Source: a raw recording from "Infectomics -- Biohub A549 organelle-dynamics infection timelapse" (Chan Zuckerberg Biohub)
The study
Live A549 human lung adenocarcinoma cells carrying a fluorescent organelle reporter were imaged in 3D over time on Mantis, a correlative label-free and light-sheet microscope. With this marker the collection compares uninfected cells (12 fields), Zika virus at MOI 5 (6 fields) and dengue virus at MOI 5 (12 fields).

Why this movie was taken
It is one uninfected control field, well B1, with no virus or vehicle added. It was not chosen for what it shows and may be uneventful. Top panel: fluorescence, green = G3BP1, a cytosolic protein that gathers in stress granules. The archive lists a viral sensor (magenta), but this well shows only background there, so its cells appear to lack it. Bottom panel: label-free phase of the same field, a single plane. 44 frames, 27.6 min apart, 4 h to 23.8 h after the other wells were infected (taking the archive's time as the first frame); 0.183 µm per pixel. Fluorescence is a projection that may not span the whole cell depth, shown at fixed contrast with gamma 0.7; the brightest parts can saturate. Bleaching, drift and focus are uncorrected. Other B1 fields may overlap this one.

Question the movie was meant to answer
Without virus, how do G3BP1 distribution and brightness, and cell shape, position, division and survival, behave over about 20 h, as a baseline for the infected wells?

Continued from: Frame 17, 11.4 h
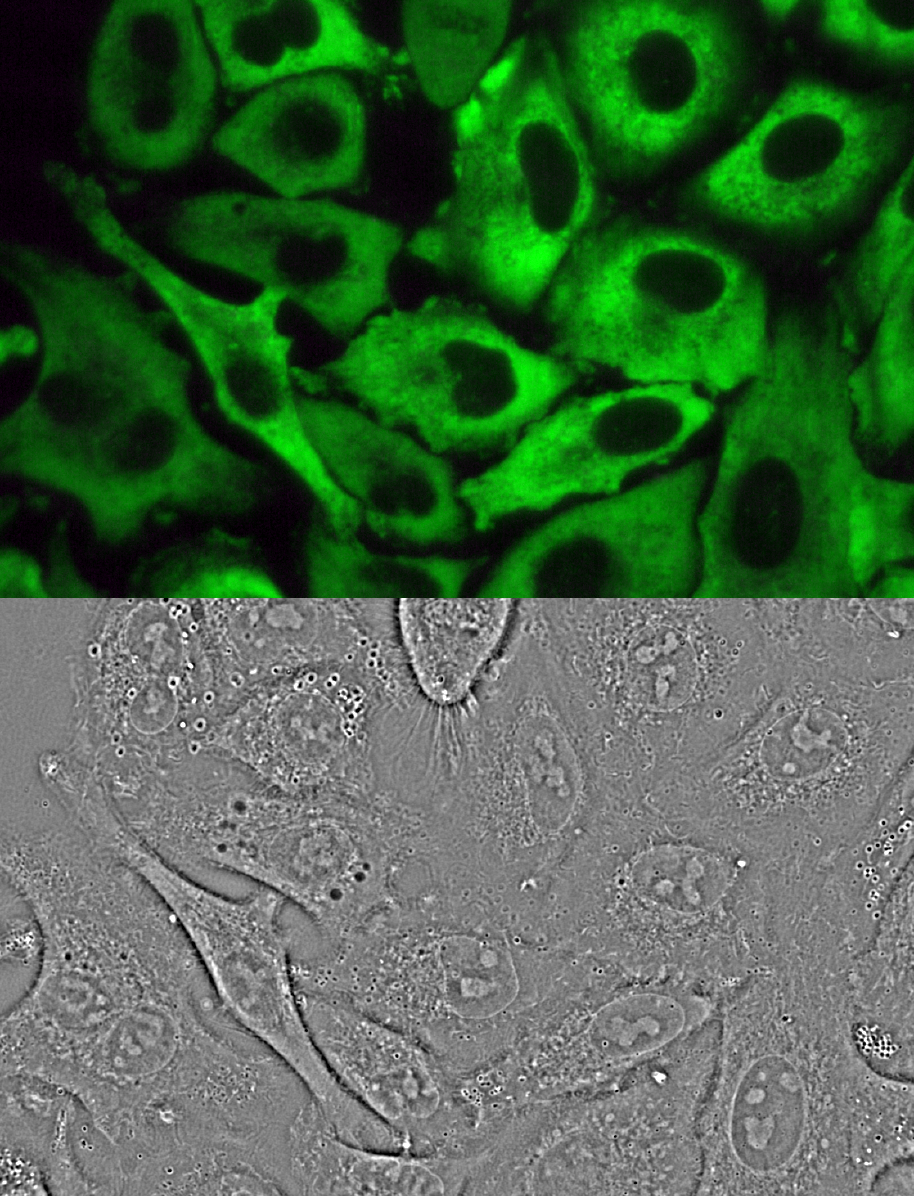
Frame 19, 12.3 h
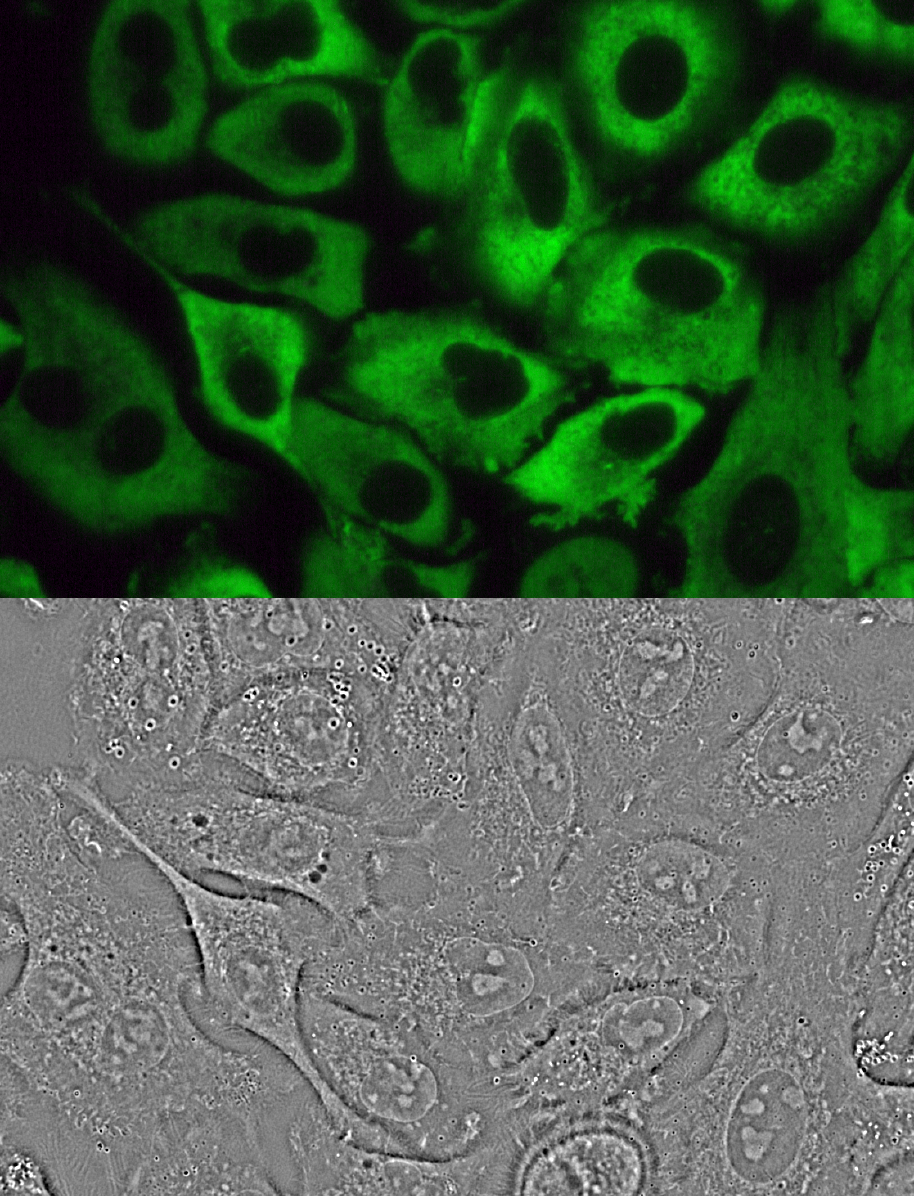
The cell at the upper edge has divided across the chromosome band it showed earlier. By 11.8 h a compact oval daughter with a faint nuclear region lies in view, separated by a dark gap from its sister, whose rim and nuclear shadow show at the field's edge. A refractile dot at their junction is probably the midbody. By 12.3 h the visible daughter has flattened back over the ground the mother left, pressed against its bright neighbour, and G3BP1 is clearly excluded from its lobed nucleus.

A fourth cell, at the lower edge, is probably entering mitosis. It was flat with a nuclear shadow at 11.8 h, but by 12.3 h it is a compact sphere, with G3BP1 throughout and no distinct nuclear shadow. The bright cell beside it, smooth-edged until then, puts branched protrusions into the vacated gap, perhaps released from contact inhibition.

The narrow cell loses its tip ruffle and side protrusion; its arm thins to a tether while its body broadens. The probable binucleate cell persists. Apart from a lone perinuclear speck in the bright protruding cell, G3BP1 remains diffuse.

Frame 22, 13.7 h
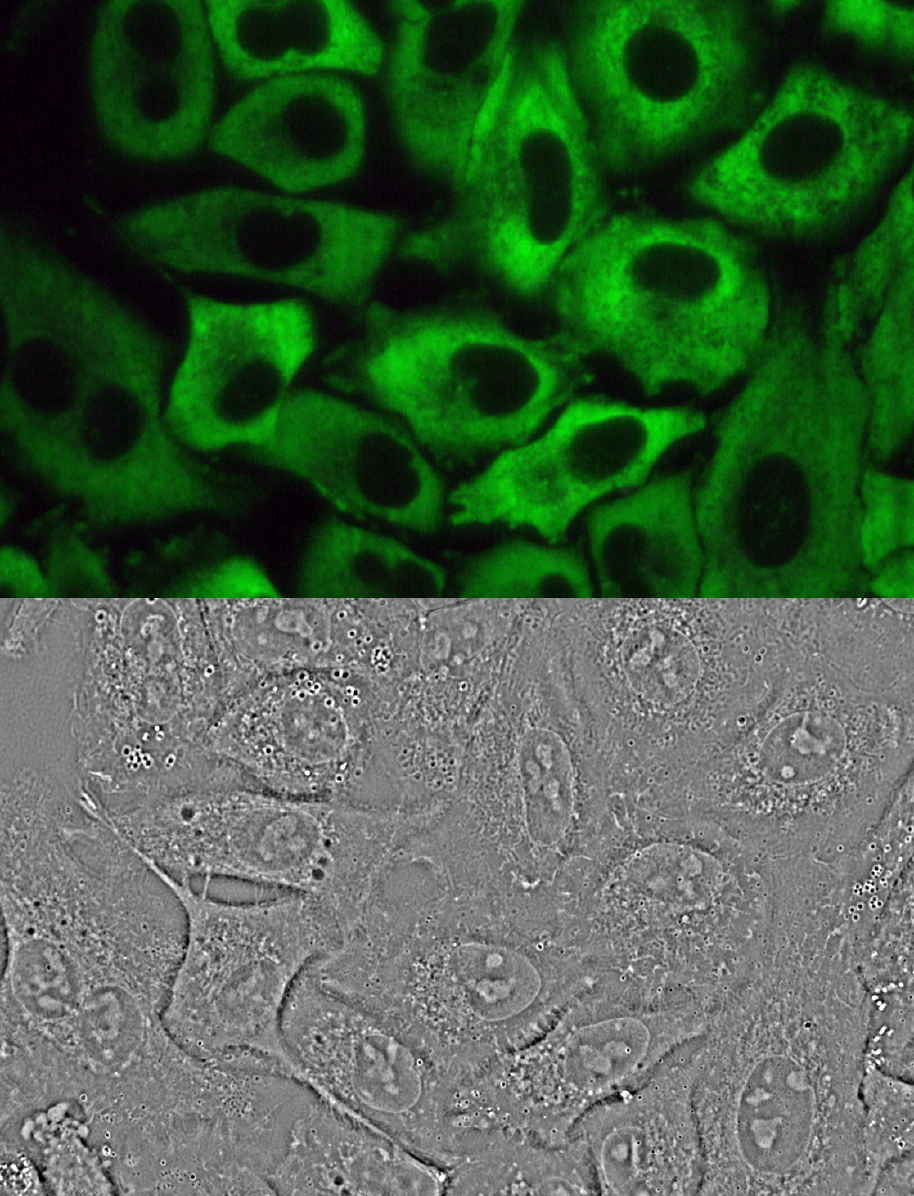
The fourth mitosis is now confirmed. Between 12.3 and 12.7 h the sphere at the lower edge cleaves: one daughter is already flattening while the other, still round, shows a small dim patch of re-forming nucleus. By 13.7 h both are spread, and the more visible one has a large nucleus with a nucleolus and clear G3BP1 exclusion. As they refill the gap, the bright neighbour loses its branched protrusions, then rebuilds a serrated front away from them. This fits contact-limited protrusion, though such fronts also turn over on their own.

The narrow cell trades reach for spread area. Its arm and rear process drain of visible G3BP1, leaving thin strands in phase, while its body broadens until it abuts the binucleate cell, whose two nuclei persist together.

A knobbly body with weak G3BP1 appears at the lower-left edge by 13.7 h; ruffling, mitotic rounding and death-related blebbing are all possible. No cell forms clear stress granules, only isolated specks such as those in the central cell's nuclear notch.

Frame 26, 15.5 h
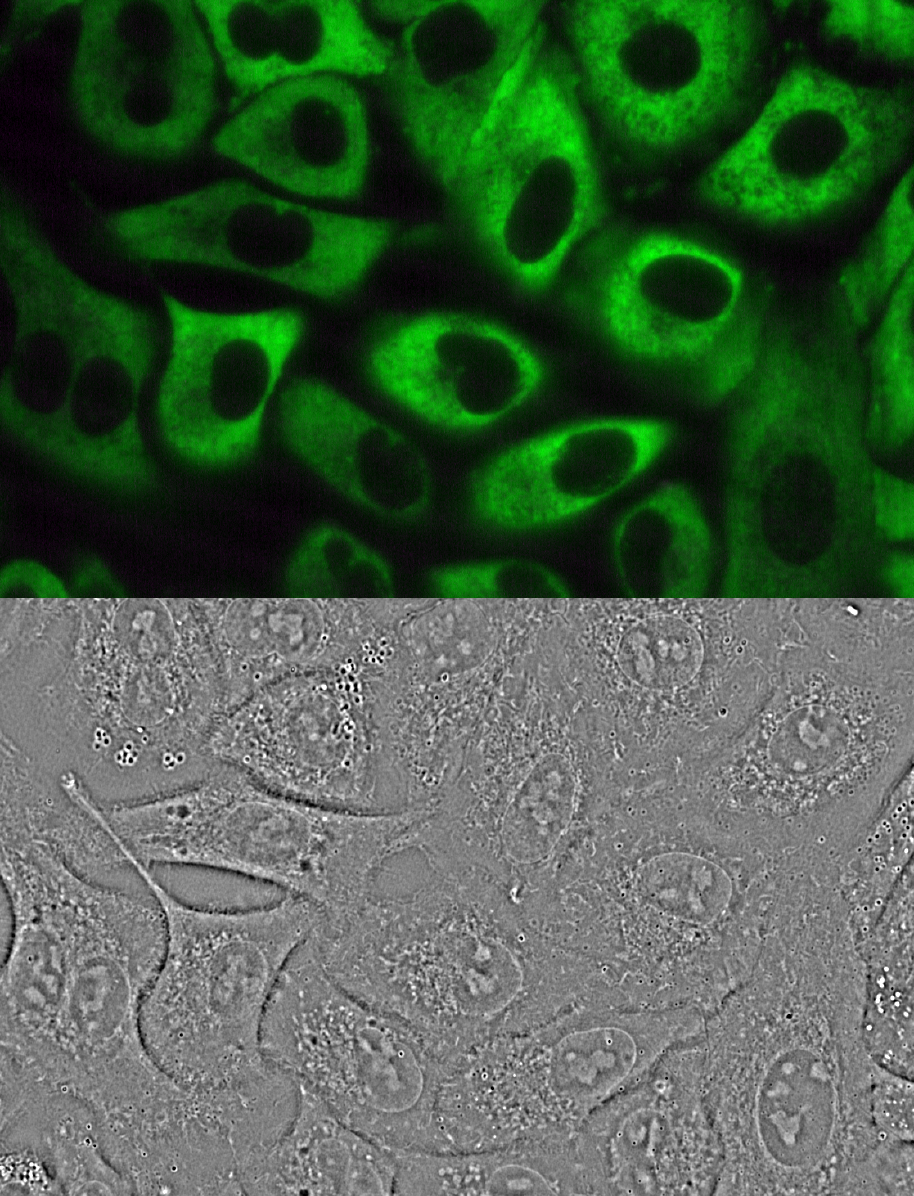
The sheet is in a quiet phase: no new mitosis is evident, and cells mainly settle against one another. The bright cell near the lower edge converts its serrated front into a broader, smoother margin by 14.6 h, probably as separate protrusions fill in and meet the neighbour. Many cells seem to shrink to smooth ovals of G3BP1 at 15.5 h, but phase shows them still spread and touching, so the fluorescence has probably shifted to a higher depth that misses thin cytoplasm. This is not collapse or a reporter response.

The narrow cell loses its lower rear process by 15.1 h, leaving a more compact body, while its long upper tether persists; adhesion release and contraction probably drive this. The knobbly body at the lower left is gone by 14.1 h, with a smooth-edged cell in its place, favouring transient ruffling or blebbing over death.

The two nuclei of the probable binucleate cell remain together, now closer. G3BP1 still forms no clear stress granules.

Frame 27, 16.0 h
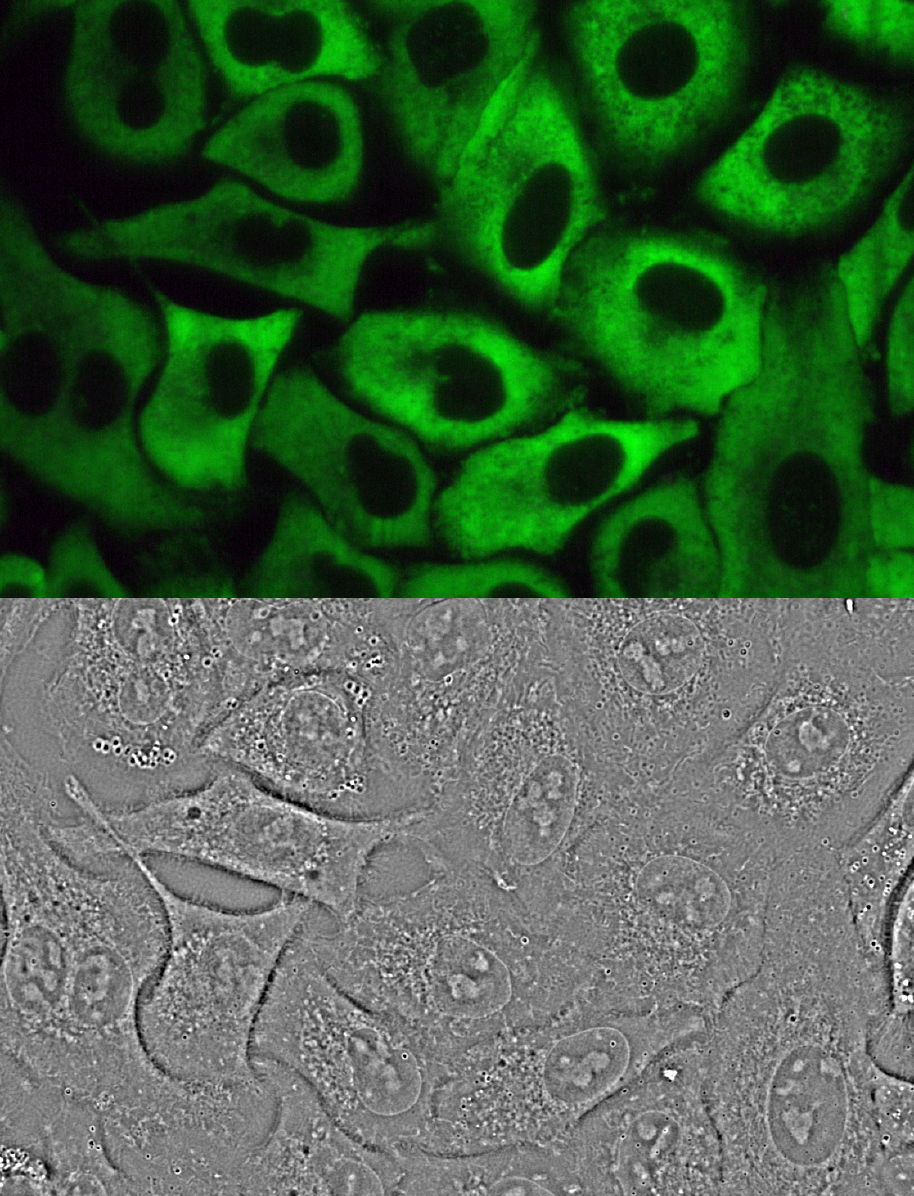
The sheet stays settled, and the smooth ovals of G3BP1 at 15.5 h have widened back to full, angular cell outlines by 16.0 h. Phase shows the central cells' spread area barely changed, so this supports a recovered imaging depth rather than respreading. It also fits the earlier view that G3BP1 extends into thin cytoplasm.

Real movement is local. The flat cell crossed by the narrow cell's tether pushes a tapered, G3BP1-containing tip further toward the open space, while its opposite side draws into a sharper concave arc between two anchored corners, probably actomyosin tension pulling against adhesions. At the right-hand border of the field, a granular cell withdraws from ground it covered, leaving a thick edge and a gap; this may be retraction or early mitotic rounding, but most of it is out of view.

The central cell's nuclear notch keeps a dim adjoining patch, consistent with a Golgi–centrosome region. The probable binucleate cell persists, and no stress granules form.

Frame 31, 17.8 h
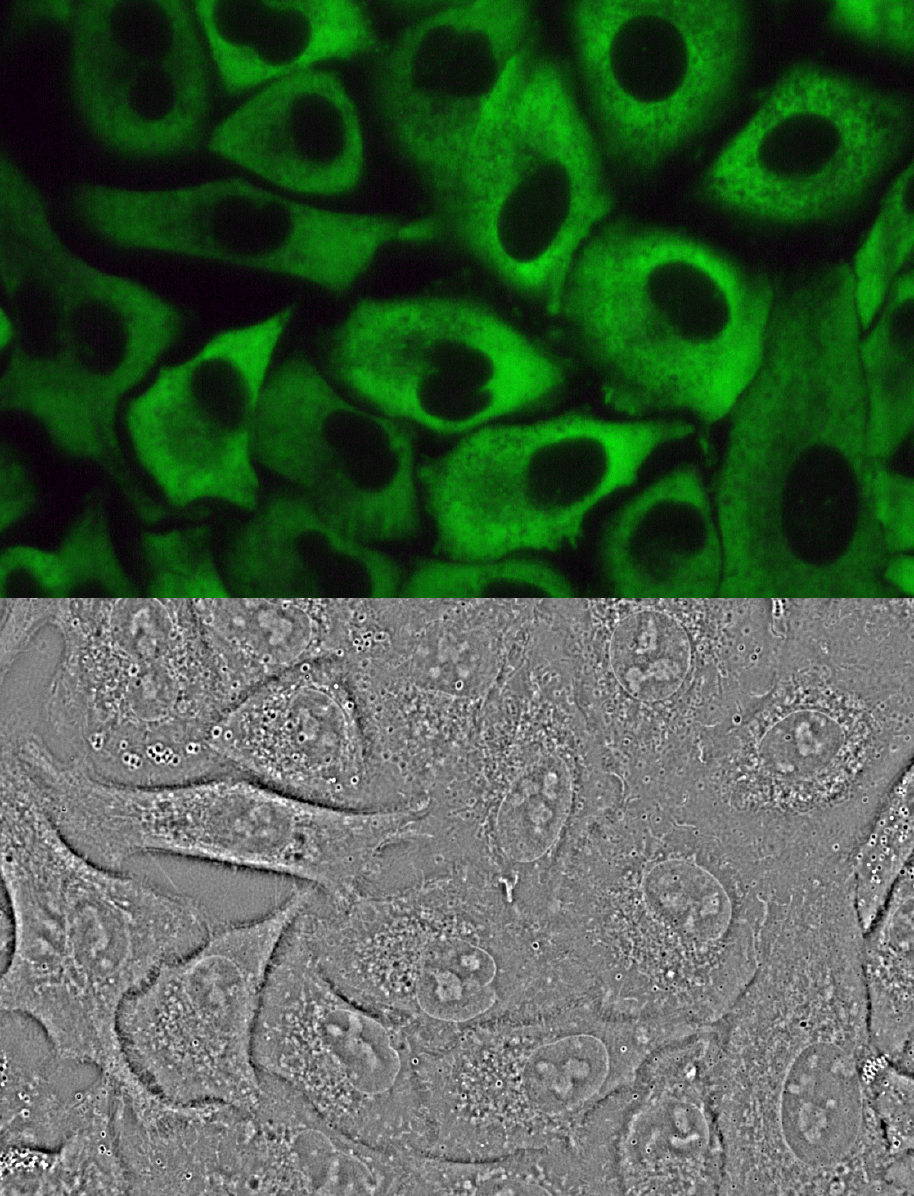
Losing one long-held adhesion lets the narrow cell reorganise. Its tether over the flat cell's tip still holds at 16.4 h, but by 16.9 h only a short, kinked stub is left and by 17.4 h even that is gone. Such abrupt recoil fits stored actomyosin tension outlasting the distal adhesions. The freed corner becomes a smooth slope, and by 17.8 h the cell raises small serrated protrusions on the side facing the binucleate cell.

The binucleate cell moves as one unit: it advances into the area the tether left while its lower margin peels back into a concave arc, exposing substrate. Its nuclei stay together, further favouring true binucleation.

The granular cell at the right-hand border refills its gap by 16.9 h; transient retraction or an unseen division are both possible. The central cell's nucleus folds more deeply, with a notch now on its opposite side, perhaps through rotation or cytoskeletal forces.

G3BP1 stays diffuse, so adhesion loss and nuclear deformation here provoke no clear stress granules.

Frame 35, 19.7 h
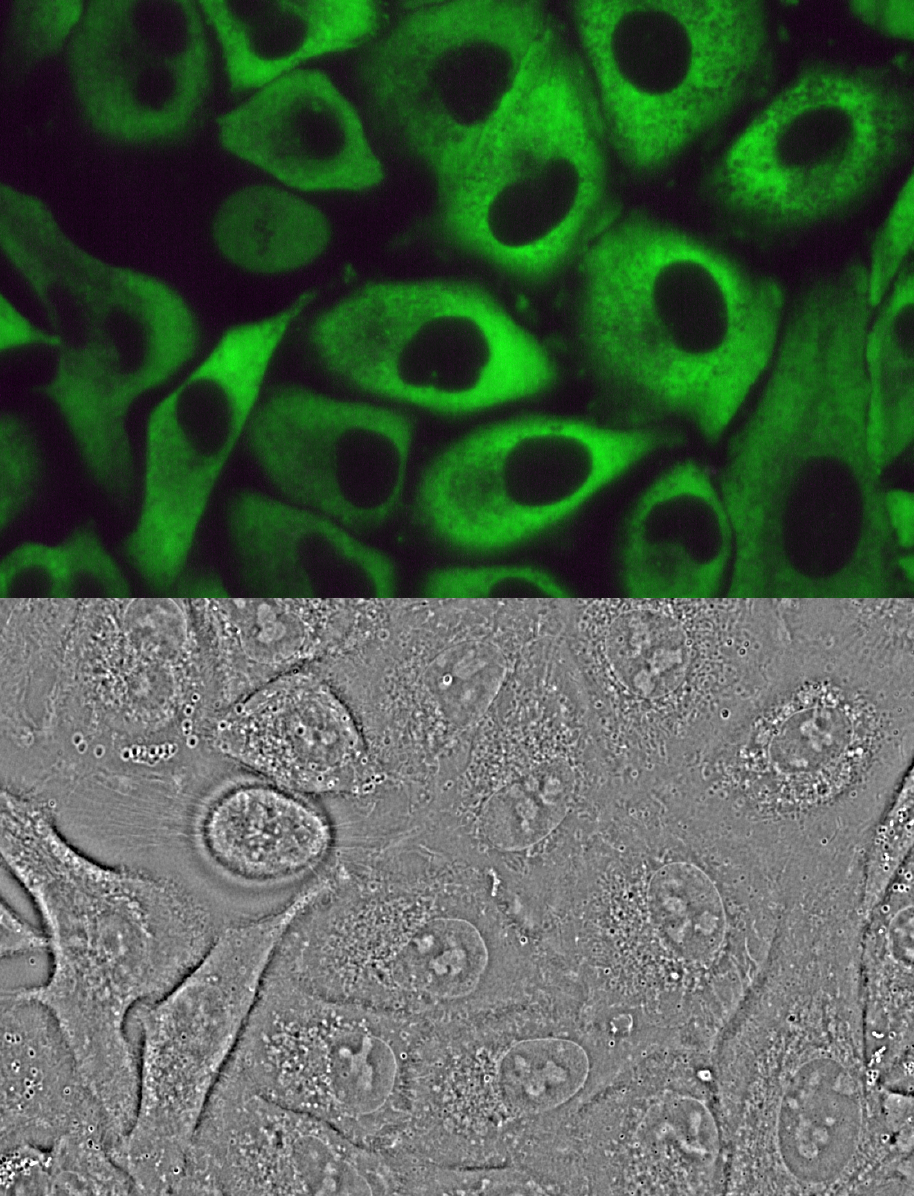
The former edge cell, the long, flat one once crossed by the narrow cell's tether, is in mitosis, and its chromosomes can be seen indirectly. Nucleoli fade by 19.2 h while the nucleus still excludes G3BP1. By 19.7 h the envelope has evidently broken down: the cell is a compact oval filled with G3BP1, except for a narrow, jagged bar that is probably chromosomes at or nearing metaphase. The bar lies across the old long axis, with retraction fibres at both ends, consistent with a spindle oriented along those tethers. Anaphase has not begun.

The narrow cell drops its broad lower-left corner between 18.3 and 19.2 h and draws into a bipolar spindle, probably by actomyosin contraction. No nuclear breakdown accompanies this, so it is a migratory change.

The central cell's deep nuclear fold largely opens by 18.3 h, leaving a small notch, so that deformation was reversible. A few perinuclear specks come and go there, but no clear stress granules form, even in mitosis.

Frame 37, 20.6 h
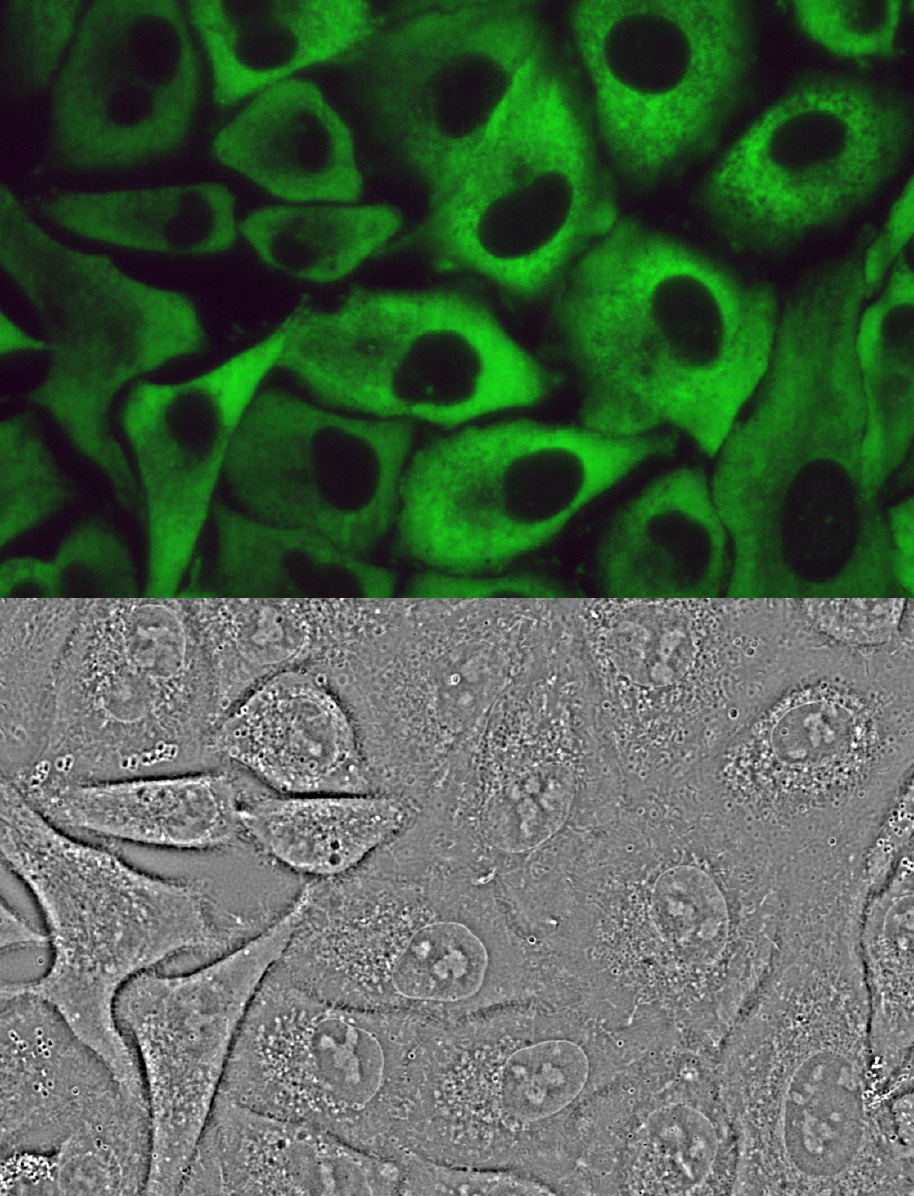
The flat cell completes the division its metaphase-like bar foretold. By 20.1 h it has cleaved across the bar, placing two similar-sized daughters along the old long axis, so the retraction fibres did predict the division axis. The left daughter already shows a rounded area free of G3BP1, while its sister's is still a narrow, irregular patch; nuclear re-formation may be slightly out of step, or the two may be sampled at different depths. By 20.6 h both have stretched, with tapered outer ends, and both exclude G3BP1 from nuclei lying near the cleavage site. A small refractile dot at their junction may be the midbody.

A cell at the upper-right corner may be dividing too. It draws back into a thick, smooth-edged body on short retraction fibres at 20.1 h and is spread again with a nuclear shadow at 20.6 h, but most of it is out of view.

The narrow cell regrows a corner beside the binucleate cell, changing from spindle to tailed triangle, so its polarity remains plastic. The binucleate cell's nuclear shadows fade although its neighbours' stay crisp. It does not round up, so its nuclei have probably moved out of the imaged depth rather than broken down.

The central cell keeps a tiny speck at its nuclear notch, but no stress granules form.

